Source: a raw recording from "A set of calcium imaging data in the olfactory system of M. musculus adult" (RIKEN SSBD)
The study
In vivo two-photon GCaMP imaging of sensory neuron cell bodies, their axon terminals in olfactory bulb glomeruli, and mitral/tufted (M/T) cell dendrites and cell bodies. The collection was made to compare activity during nasal airflow and during odors at several dilutions.

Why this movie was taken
It is one trial (trial 1, field posterior1, airflow rate 300, probably mL/min) of a series that also has rates 50, 100 and 200. It shows M/T cell dendrites in glomeruli of a living adult mouse; the GCaMP variant is not recorded. Both panels show the same 509 x 509 µm field, 1.99 µm per pixel. Left: fluorescence in gray, fixed contrast, lightly smoothed. Right: dF/F against the mean of 0-9 s, 4 µm blur: black no change, red +30%, yellow +80%, white +150% or more, blue -25%, cyan -50%. There are 104 frames 0.429 s apart, 0.0 to 44.2 s, each a 3-frame running mean. Airflow times are not recorded; onset near 13 s is only inferred from sampled trials of the series, and the end is unknown. There is no motion or bleaching correction. Sniffs cannot be resolved; fast flicker or banding may be aliasing.

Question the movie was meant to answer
Does calcium signal in M/T dendrites change during nasal airflow, and if so where, when and in which direction?

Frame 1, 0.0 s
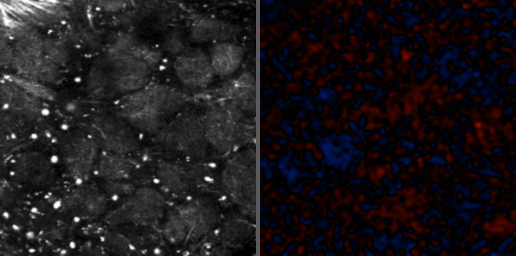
The mouse's mitral and tufted cells are near resting calcium, with only weak, uneven activity before the inferred airflow onset. Their apical dendrites branch into tufts inside the glomeruli, the dim rounded domains roughly 50-100 µm across, separated by darker borders where juxtaglomerular cell bodies usually lie. GCaMP brightens as calcium enters these tufts through synaptic receptors and voltage-gated channels.

From other work, each glomerulus gathers axons from sensory neurons sharing one odorant receptor, and these excite the tufts directly and through external tufted cells. Periglomerular and short-axon cells inhibit within and between glomeruli. Many sensory neurons also respond to mechanical force, so airflow alone could excite some glomeruli and, through inhibition, quiet others. The trial tests that.

Most of the dF/F map is fine-grained noise, but some deviations fill glomerulus-sized patches: one left of centre sits below its baseline mean, while several central and right-hand domains sit slightly above. Tufts of a glomerulus share input and are electrically coupled, so these patches probably reflect slow spontaneous or breathing-driven drifts, though slight tissue movement could contribute. The compact bright spots and the corner fibres show no matching dF/F signal; they are possibly autofluorescent deposits and meningeal collagen rather than active dendrites.

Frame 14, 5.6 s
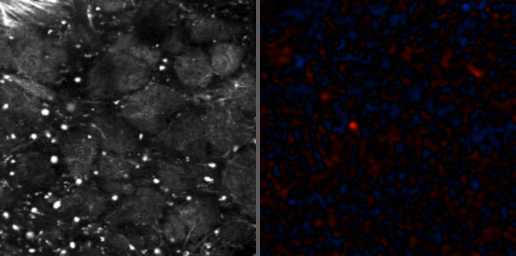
The mitral and tufted cells are still idling before the inferred airflow, but at least one glomerulus drifts slowly on its own. The tuft domain left of centre stays about 5% below its mean for nearly 2 s, reaches it near 2.1-2.6 s, rises about 5% above it around 3.9 s, then fades back by 5.6 s. Its neighbours do not follow, which favours a local change in tuft calcium over tissue movement, probably from shared spontaneous input or bursting external tufted cells. One swing cannot show whether this is a rhythm. The central and right-hand elevations seen at the start have not persisted, so they were passing fluctuations or noise.

At 5.6 s a spot roughly 15 µm across brightens by about 20% beside a curved process, having been slightly dim there at 1.7-2.6 s. It could be a juxtaglomerular cell body or dendrite firing, though a small shift of the process would look similar. The thin streak bordering the two round upper-right glomeruli is equally ambiguous. These swings set the background that any airflow response must exceed.

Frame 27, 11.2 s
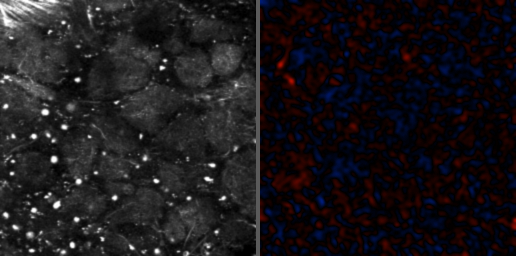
The mitral and tufted tufts keep fluctuating glomerulus by glomerulus, with no sustained response across the field before the inferred airflow onset. The tuft domain left of centre, probably the one that swung earlier, rises as a whole at 6.4 s. It has largely faded by 7.3 s and lies slightly below its mean by 10.3 s. A rise that fills one domain and spares its neighbours fits shared spontaneous or breathing-related drive, with electrical coupling synchronising the tufts. Several lower glomeruli rise weakly around 10.3 s and fade, while the lower-left one remains modestly raised at 11.2 s.

The small spot beside the curved process dims after 5.6 s, is absent at 7.3-8.6 s, returns at 9.4-10.3 s and weakens again. This recurrence makes a repeatedly active juxtaglomerular cell or dendrite more likely, although recurring movement remains possible. The new upper-left streaks sit beside a dimmed area, so a slight tissue shift could explain them.

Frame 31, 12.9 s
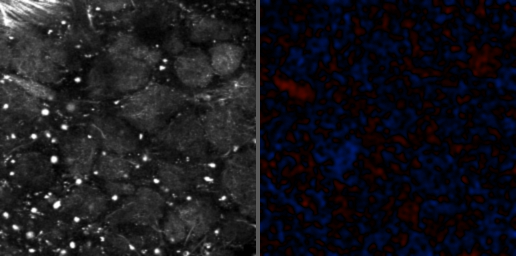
The mitral and tufted tufts still show no shared response as the inferred airflow onset approaches; single glomeruli keep drifting in different directions. The domain left of centre falls about 5% below its mean again by 12.9 s, repeating its earlier swings, while the lower-left glomerulus loses its modest rise by about 12.4 s. The small round upper-right glomerulus lifts weakly at 12.0 s, nearly loses the rise at 12.4 s and lifts again at 12.9 s, possibly aliased breathing-related drive, so it cannot yet be called an airflow response.

The clearest change lies in the oblique fibre bundle at the upper left, which brightens along about 75 µm at 12.0 s, by roughly 10-15%, and weakens slightly by 12.9 s. Calcium entering a bundle of dendrites could do this. However, the rise follows streaks along the same bundle that already suggested movement, so fibres shifting into focus remain at least as likely.

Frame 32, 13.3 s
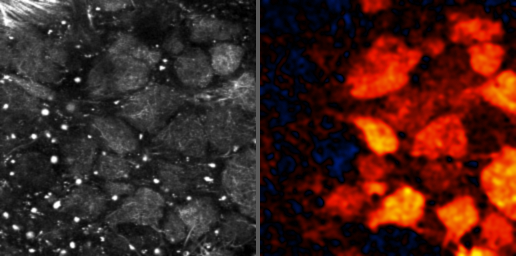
The mitral and tufted cells now respond together: within one displayed frame, calcium rises in the tufts of more than a dozen glomeruli, by roughly 20-60%, far above their earlier drifts. The timing matches the inferred airflow onset. Whole domains brighten up to sharp borders while the compact deposits stay in place, so movement cannot explain it. The running mean probably dilutes the first jump.

The response is selective. Tufts at the right edge, in the lower glomeruli and in a tapered central one rise most. The small round upper-right glomerulus rises clearly, but its larger round neighbour gains only about 10%, and the left third is nearly silent. This patchwork suggests that sensory input differs between glomeruli, probably through mechanical sensitivity or trace odorants in the air, with external tufted cells amplifying it; in other rodent work, airflow drives sensory axons in about half of all glomeruli, with unequal strength (PMC13116878). The left-of-centre domain stays below its mean, but was already low, so this is not yet evidence of inhibition.

The oblique bundle's rise has gone, making a passing focus shift likelier.

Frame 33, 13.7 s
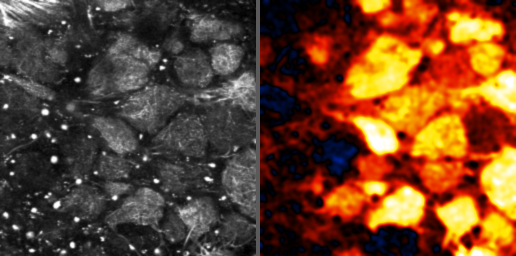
The mitral and tufted tufts are still being driven harder: the first responders roughly double, with the large upper-central domain reaching about 80-100% and the tapered one about 150%. Much of this second step could be the running mean still catching up with one abrupt jump, so the true rise may be faster than it looks.

Averaging alone explains the later joiners less well. The domain between the large and tapered glomeruli climbs from below 20% to about 60%, and a small upper-left patch appears. The larger round upper-right glomerulus, which I called nearly unchanged, now reaches about 30-40%. These tufts probably receive weaker or later sensory input, boosted by external tufted cells. The faint rise between domains may be dendrites, or out-of-focus light.

The left-of-centre domain remains below its mean without clearly deepening. Inhibition may be holding it there, but its earlier low phase could simply be continuing.

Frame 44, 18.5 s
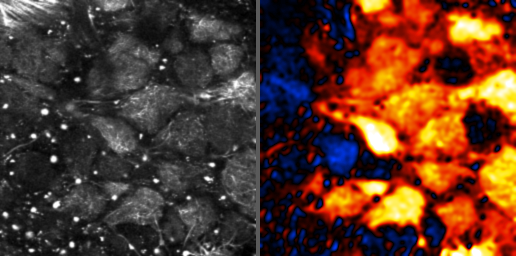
The mitral and tufted tufts peak near 14.2-14.6 s, then decline at rates that differ between glomeruli, so the response turns from broad to more selective. The large upper-central domain falls from about 140% to 45% by 17.6 s. The tapered one stays near 150% on the map, but that is the map's ceiling: its fluorescence drops by roughly a third from its peak by 18.5 s, so it declines too, only more slowly. Sensory adaptation and periglomerular or short-axon inhibition probably curb the tufts, though weakening airflow is possible.

The larger round upper-right glomerulus keeps only about 10% of rise by 15.4 s and is back at its mean by 17.6 s. The small domain below the tapered one peaks near 50% and ends just below its mean, as if brief excitation were overtaken by inhibition.

The left-of-centre domain deepens to about -15 to -20% and holds there, longer and lower than its earlier swings, which strengthens the case for inhibition or lost tonic drive. Dimming farther left is less secure, since the oblique bundle there first brightens and then dims, beside streaks that suggest a tissue shift.

A small cell body below the large lower glomerulus, joined to it by a thin dendrite, climbs to about 110% by 15.5 s, after the tufts. It is probably one tufted cell.

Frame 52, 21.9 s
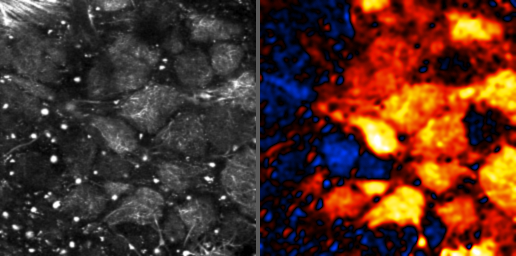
The mitral and tufted cells settle into a sustained, glomerulus-specific state, with strong excitation beside steady suppression. The tapered glomerulus slips from about 140% to 125%, and the large upper-central domain falls further, to roughly 30%. By contrast, the large lower glomerulus strengthens to about 130% until 20.2-20.6 s and then eases to 90%, while the fan-shaped central one dips to 40% and recovers to nearly 60% by 21.5 s. These opposite swings make weakening airflow a poor sole explanation. They suggest local adjustments of sensory drive and inhibition, although aliased breathing could contribute.

The small domain below the tapered glomerulus now lies below its mean as a whole, by only about 5-10% from 19.7 s, joining the left-of-centre domain, which holds near -15 to -17%. Their sharp borders and persistence favour reduced tuft calcium, probably through periglomerular or short-axon inhibition recruited by active neighbours, though loss of tonic sensory input remains possible. Suppression is not uniform: the larger round upper-right glomerulus drifts to just above its mean.

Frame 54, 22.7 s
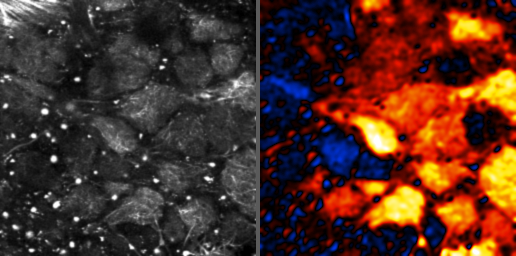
The mitral and tufted tufts are re-weighting again, with drive easing in a cluster of central glomeruli while lower ones strengthen. Within about 0.8 s the large upper-central domain slips from roughly 30% to below 20%. The fan-shaped glomerulus falls from about 60% to 40%, undoing its recent recovery, and its right-hand neighbour eases less. The tapered glomerulus, though adjacent, holds near 125-130%, and the large lower one and the rounded one to its right brighten by about 10%. That split argues against a general loss of airflow or a focus change.

The fan-shaped glomerulus has now dipped twice, which suggests fluctuating sensory drive or inhibition rather than simple adaptation. Aliased breathing, with a different phase in each glomerulus, could look similar.

The two suppressed domains stay below their means but do not deepen as the fan-shaped and upper-central domains fade. If lateral inhibition holds them down, its source is more likely the persistently active glomeruli, though these frames cannot identify it. In other work only about 5% of surrounding glomeruli strongly inhibit a given mitral or tufted cell (PMC6367436), so the source need not be the nearest neighbour.

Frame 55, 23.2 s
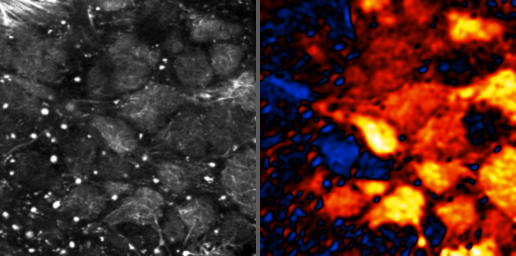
The mitral and tufted tufts keep losing some drive, and the decline now reaches beyond the central cluster. The fan-shaped glomerulus slips from about 40% to 30%, and its right-hand neighbour, which had lagged, falls by a similar amount. The large lower glomerulus and the rounded one to its right give back their recent gain, and the tapered one dims from about 127% to 116%. Because more glomeruli now fall together, a shared cause such as a breathing phase or slightly weaker airflow becomes more plausible than I allowed at 22.7 s. The steps are small, though, and neighbouring frames overlap in the running mean.

The suppressed domains do not rebound: the left-of-centre one holds near -15%, and the unexcited domain right of the fan-shaped one's neighbour stays at its mean. If lateral inhibition maintains these lows, this modest easing of excitation is too small, or too recent, to release them.

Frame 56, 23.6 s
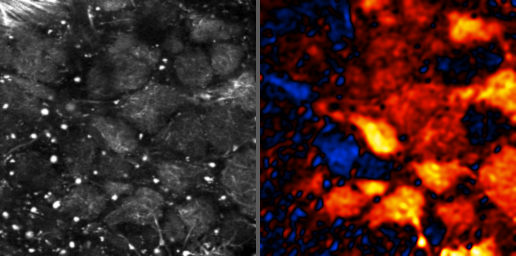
The mitral and tufted tufts now lose drive in many glomeruli at once, and more steeply than in the previous step. The right-edge glomerulus falls from about 63% to 40%, the large lower one from about 88% to 65%, its rounded right-hand neighbour from about 45% to 27%, and the tapered one from about 116% to 90%. The fan-shaped glomerulus and its neighbour slip further, which strengthens the case for a shared cause: a breathing phase, weakening airflow or common sensory adaptation. The fall is uneven, however. The glomerulus between this neighbour and the lower ones barely eases, and the upper-right patch loses only about a fifth.

The tufted cell below the large lower glomerulus does the opposite: its body, bright since early in the response, climbs from about 90% to 113%, and its thin dendrite brightens as the surrounding tuft dims. One cell can therefore depart from its glomerulus, perhaps because it is released from inhibition. Its body and dendrite stay in place, so movement is an unlikely cause.

The quiet domains show no release: the larger round upper-right glomerulus and the unexcited right-hand one stay at their means. Simple disinhibition would predict a rise there, though it may need longer to appear.

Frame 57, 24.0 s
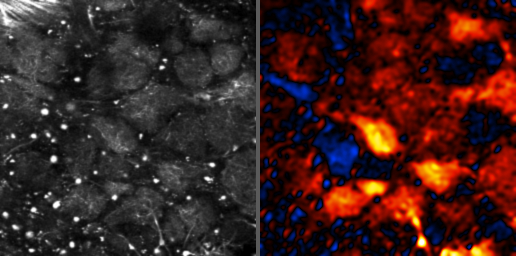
The mitral and tufted tufts are losing airflow drive quickly across much of the field, but the glomeruli now split into fast-falling and persistent groups. Over this and the previous step the large lower glomerulus drops from about 88% to 40%, and the right-edge one from about 63% to 17%. The rounded lower one, the fan-shaped one and its neighbour sink to roughly 10-13%. The running mean probably blunts a steeper fall, so airflow ending about 10 s after onset now seems likelier than gradual adaptation, though a breathing phase is not excluded.

The glomerulus between this group and the lower ones and the small one left of the large lower glomerulus barely change, while the tapered one falls at an intermediate rate, from about 116% to 78%. Their sharp borders rule out general defocus. Lingering odorant or slower sensory input could sustain them.

The tufted cell below the large lower glomerulus brightens further, to about 127%, as its tuft fades. A rise cannot be slow calcium clearance alone, so the cell is probably still firing or newly released. The left-of-centre domain remains suppressed near -15%, while the small one below the tapered glomerulus returns to about its mean.

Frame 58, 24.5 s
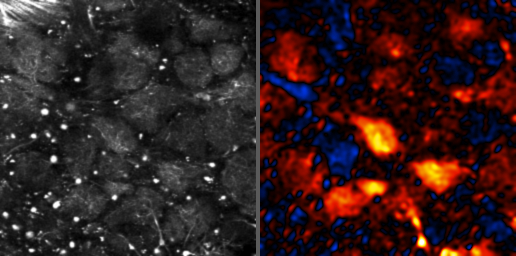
The mitral and tufted tufts in the fast-falling group have nearly lost their airflow response, while the persistent glomeruli hold on, so the split widens. The fan-shaped glomerulus and its right-hand neighbour approach baseline, and the right-edge one falls below 10%. The upper-right patch, slower at first, now drops from about 43% to 24%. The tapered glomerulus eases only to about 73% and the one above the lower group holds near 60%, which GCaMP decay alone would not explain if all input had stopped together. They probably still receive sensory drive or sustain themselves through external tufted cells.

The small domain below the tapered one rises about 5% above its mean although the tapered one stays bright, so that neighbour is unlikely to be its only source of suppression. The left-of-centre domain eases slightly, to about -11%. The upper-left glomerulus, silent during the airflow response, rises to nearly 20%, possibly a rebound as airflow ends, though its own drift is not yet excluded.

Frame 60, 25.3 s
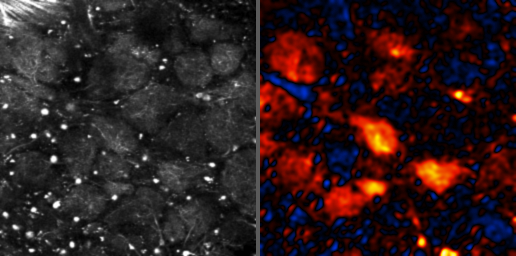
The mitral and tufted tufts have moved into an off-response: the fast-falling glomeruli finish their decline as some left-hand ones gain calcium. The large lower glomerulus and right-edge tufts come close to baseline, the upper-right patch drops from about 24% to 10%, and the tufts in the lower-right corner dip about 9% below their mean. This fits airflow ending, with a mild undershoot probably from outlasting inhibition or lost tonic drive.

The upper-left glomerulus becomes more evenly raised, at about 20%, and its left-edge neighbour rises too, while the left-of-centre domain recovers to roughly -6%. These gains strengthen the rebound idea, probably through release from inhibition, although delayed sensory input could also contribute.

A compact body just below the larger round upper-right glomerulus joins in, brightening from about 45% to 87% as its surroundings go dark. It is probably a juxtaglomerular neuron; in other work about 3% of odour-responsive ones fire at stimulus offset (PMC3578271).

The tapered glomerulus and the one above the lower group now fade slowly, to about 60% and 53%. The tufted cell below the large lower glomerulus finally dims, its dendrite ahead of its body.

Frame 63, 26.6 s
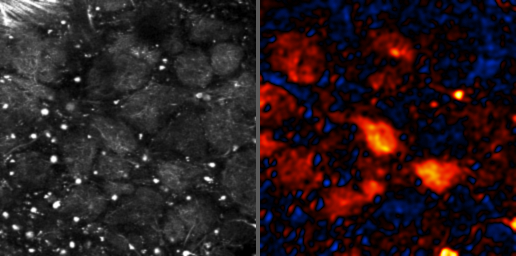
The mitral and tufted tufts continue their off-phase: leftover excitation drains at glomerulus-specific rates while long-suppressed tufts regain calcium. The left-of-centre domain climbs smoothly from about -6% to its mean by 26.6 s, which suggests that inhibition, or the loss of tonic drive, outlasted the probable end of airflow by 2 s or more. It recovers while the tapered glomerulus beside it dims only slightly from about 60%, so that neighbour's activity alone is unlikely to have held it down.

The small glomerulus left of the large lower one, previously persistent, roughly halves to about 32%, as expected if its input has now stopped. The glomerulus above the lower group fades much less, so some drive probably lingers there.

The clearest undershoot is in the small round upper-right glomerulus, strongly driven at onset, which sinks about 10% below its mean; the large lower one reaches only about -5%. The upper-left rise stops growing and eases, consistent with a brief rebound. The tufted cell below the large lower glomerulus falls to about 13%, while the juxtaglomerular body below the larger round upper-right glomerulus stays near its 100% peak.

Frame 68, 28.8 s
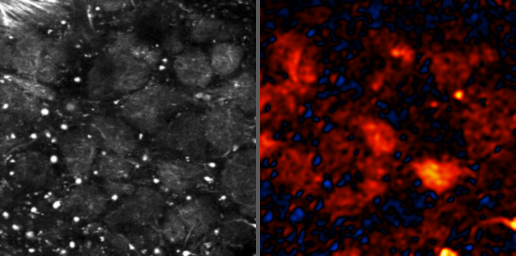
The mitral and tufted tufts move from airflow decay toward a weak rebound in several formerly quiet or undershooting glomeruli. The larger round upper-right glomerulus, excited only briefly at onset, rises steadily from about its mean to roughly 11%, and the right-hand domain that airflow barely excited does the same. The small round upper-right glomerulus climbs from about -10% to +6%, the large lower one returns close to baseline, and the left-of-centre domain overshoots by about 10%. Release from inhibition, or returning breathing-related drive, could explain this. A slow focus drift may add to it, but the domain-shaped rises, and the fan-shaped glomerulus staying flat, favour tuft calcium.

The tapered glomerulus meanwhile falls from about 53% to 30%, whereas the one above the lower group holds near 48%. Their divergence suggests that the latter still receives input, or that its external tufted cells sustain it.

The juxtaglomerular body below the larger round upper-right glomerulus fades from about 100% to 65%, so its off-response lasts several seconds. The upper-left rise narrows to an oblique streak, and a curved process at the lower right brightens; either could be dendritic calcium, but slight movement remains as likely.

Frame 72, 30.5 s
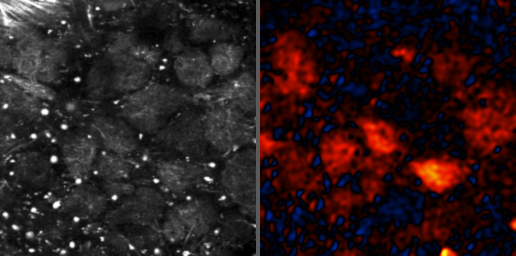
The broad rebound breaks up, and the mitral and tufted tufts return to glomerulus-specific activity. The left-of-centre domain, suppressed throughout the response, climbs from about 10% at 28.8 s to 20% by 29.6 s and stays raised to 30.5 s. The rise fills the domain, so its tuft calcium probably increases as shared excitation outruns waning inhibition. A true post-inhibitory rebound is possible, but so is the return of its own slow swings from before the airflow.

The right-hand domain that airflow barely excited also strengthens, to nearly 20%, then eases slightly, while the larger round upper-right glomerulus fades from about 14% to 8%. The large lower one slips only slightly below its mean. These opposite changes weaken focus drift as the main cause of the earlier lift.

The glomerulus above the lower group still holds near 50%, and the tapered one near 30%, so some drive probably outlasts the airflow. The juxtaglomerular body below the larger round upper-right glomerulus ends its off-response, falling below 20%. The lower-right curved process falls silent, consistent with a brief dendritic event or small movement.

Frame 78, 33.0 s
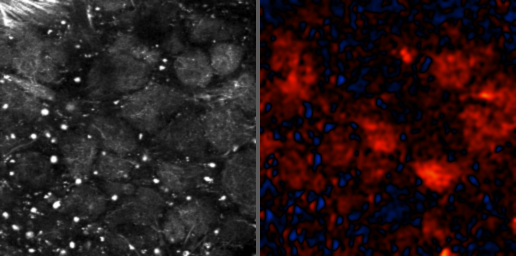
The leftover excitation keeps weakening, and the mitral and tufted tufts look increasingly governed by their own slow fluctuations. The glomerulus above the lower group, which had held out longest, falls from about 46% to 30%, and the tapered one from about 31% to 21%. The decline fits waning residual drive, though over so few seconds it could also be one swing of fluctuating activity.

The left-of-centre domain keeps its rise of about 20% until 31.3 s, then drops to roughly 10% by 32.2-32.6 s. An elevation of only 2-3 s could be a brief post-inhibitory rebound or its earlier slow swings returning.

The larger round upper-right glomerulus instead rises again to about 14%, its second such lift since the probable airflow offset, so recurrent breathing-related drive seems likelier than a single rebound. The right-hand domain also recovers a little after a dip near 31.8 s. The thin streak beside it strengthens to about 40%, but it follows fibres, so slight movement may contribute there.

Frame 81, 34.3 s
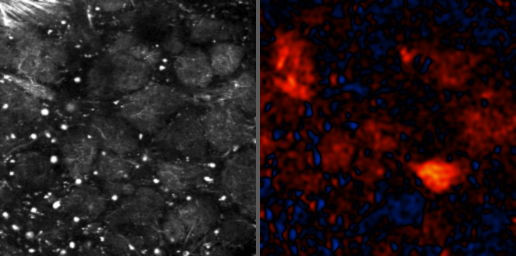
The mitral and tufted tufts diverge again: two separate glomeruli regain calcium while others lose their weak elevation. The glomerulus above the lower group climbs from about 30% to 42%, and the upper-left one rises over the same second from about 11% to 19%. Renewed sensory or breathing-related drive, or bursting external tufted cells, could re-excite the former's tufts, so calcium left over from the airflow is no longer enough to explain it.

Over the same 1.3 s the tapered glomerulus falls to about 12%, while the right-hand domain and the larger round upper-right glomerulus slip by only a few percent. The large lower one dips about 5% below its mean again. Opposite changes within sharp domain borders argue against focus drift and for glomerulus-specific drive, although lateral inhibition from the two re-excited glomeruli cannot be tested here. The right-hand fibre streak roughly halves, more than its neighbouring tufts, so dendritic calcium or slight movement both remain possible.

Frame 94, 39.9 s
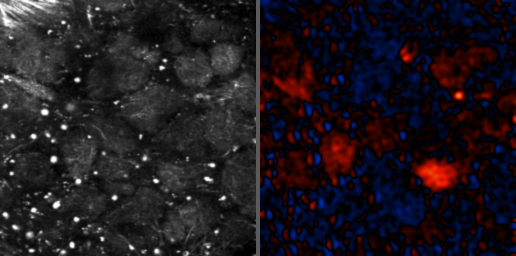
Well after the probable airflow offset, the mitral and tufted tufts are still driven in separate episodes rather than settling at rest. The glomerulus above the lower group loses most of its rise, from about 42% to 11% by 36.9 s, then regains about 37% by 39.1 s and eases. Such a collapse and recovery cannot be draining airflow calcium. It suggests renewed input, probably from fluctuating sensory or breathing-related drive, or external tufted bursts.

The left-of-centre domain meanwhile rises to about 23% at 35.6-36.1 s and falls only partly. This second elevation favours its own recurring slow activity over a single post-inhibitory rebound. The upper-left rise fades to below 5%, and the large upper-central domain slips about 4% below its mean by 39.9 s, too little to call suppression.

Just below the larger round upper-right glomerulus, the compact body that lit up after the airflow is active again: it appears faintly near 36.9 s, is strong by 38.2 s, peaks near 54% at 39.1 s and weakens by 39.9 s. A second event at the same fixed place, beside an equally compact neighbour that stays steady, makes a spontaneously active juxtaglomerular cell more likely than movement.

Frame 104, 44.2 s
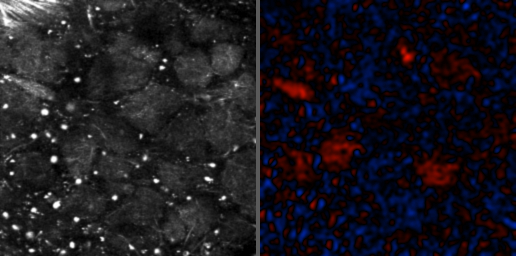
The mitral and tufted tufts end the trial close to their pre-airflow state, with weak activity confined to a few glomeruli. The one above the lower group drops from about 32% to 14% by 40.8 s, recovers to about 25% at 42.1 s, then eases to about 11%. These smaller bouts fit fluctuating sensory or breathing-related drive, or external tufted bursts. The left-of-centre domain stays raised by 13-20% for several seconds and softens only late, longer than its early swings, so a slow rhythm alone explains it less well; slow focus drift could add to it.

The slight upper-central dip largely recovers by 42.1 s, so it was no lasting suppression. The compact body below the larger round upper-right glomerulus fades by about 42 s, ending its second juxtaglomerular calcium transient. The oblique upper-left bundle brightens as its glomerulus fades, leaving dendritic calcium or movement possible.

In this trial, calcium rose abruptly in many glomeruli near the inferred onset, fell in at least two, and largely reversed after about 23 s, with offset timing still inferred.

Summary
Mitral and tufted cells receive odorant-receptor-specific sensory input through dendritic tufts in glomeruli, where local interneurons can inhibit them. GCaMP here reports tuft calcium. Before about 13 s, single glomeruli drifted weakly and independently; the left-of-centre one swung by about 5% around its mean. At 13.3-13.7 s calcium rose abruptly in more than a dozen glomeruli, peaking near 14.2-14.6 s at or above 150% in the strongest. The response then became selective: the upper-central tufts faded quickly, the tapered glomerulus declined more slowly from a peak above the map's 150% ceiling, and the left-of-centre one fell to about -15 to -20%. The small domain below the tapered one, excited at first, ended only 5-10% below its mean. Sensory adaptation and lateral inhibition probably shaped this, but neither was measured. From about 23 s many glomeruli lost calcium within 2 s, probably as airflow ended, while others decayed slowly. A juxtaglomerular body and some quiet left-hand tufts then brightened, an apparent off-response. The left-of-centre domain recovered by 26.6 s and later rose about 20% above its mean. Weak, glomerulus-specific bouts continued to 44.2 s, when most tufts were near baseline.

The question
Partly. Tuft calcium clearly changes near the inferred airflow onset, mostly upward and in specific glomeruli. The frames at 13.3 and 13.7 s show whole domains brightening to sharp borders, strongest in the tapered, upper-central, right-edge and lower glomeruli, while the left third stays weak. Decreases occur in at least two glomeruli: clearly in the left-of-centre one, already low before onset, and slightly in the small one below the tapered glomerulus, which first rose. The frame at 23.6 s shows excitation falling beside this suppression; 28.8 and 44.2 s show its reversal. Two other trials at this rate repeat the onset, the left-of-centre fall (about -17%) and the decline near 23 s, so these are not chance drifts. In single trials at 200, 100 and 50 that fall was shallower, suggesting rate dependence. Without recorded airflow times or a no-flow control, causation is unproven, and mechanical drive cannot be separated from trace odorants.

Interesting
1. The small domain below the tapered glomerulus rose to about 50%, then fell 5-10% below its mean, while the larger round upper-right one rose to about 40% and only returned to its mean. Fast excitation may be overtaken by slower inhibition. The brief excitation is clear, the suppression small, the mechanism uncertain. Test: image sensory terminals and tufts together, then block GABA receptors locally.

2. The glomerulus above the lower group outlasted the general decline, holding near 50% at 30.5 s, then collapsed to 11% at 36.9 s and recovered to 37% at 39.1 s. Lingering odorant, breathing or external tufted bursts could drive it. Confidence is high for the bouts, low for the cause. Test: record respiration, repeat with filtered air, and silence external tufted cells.

3. Two single cells left their surroundings' time course. A probable tufted cell with its dendrite in the large lower glomerulus was bright from about 14.6 s, rose further to 127% at 24.0 s as its tuft dimmed, and faded by about 26.6 s. A probable juxtaglomerular cell below the larger round upper-right glomerulus reached about 100% at 25.8-26.6 s and relit to 54% at 39.1 s. Both post-decline rises recur in the other two trials at this rate. Confidence is high for the events, moderate for the cell types. Test: sparse labelling with faster volumetric imaging, and varied airflow duration.

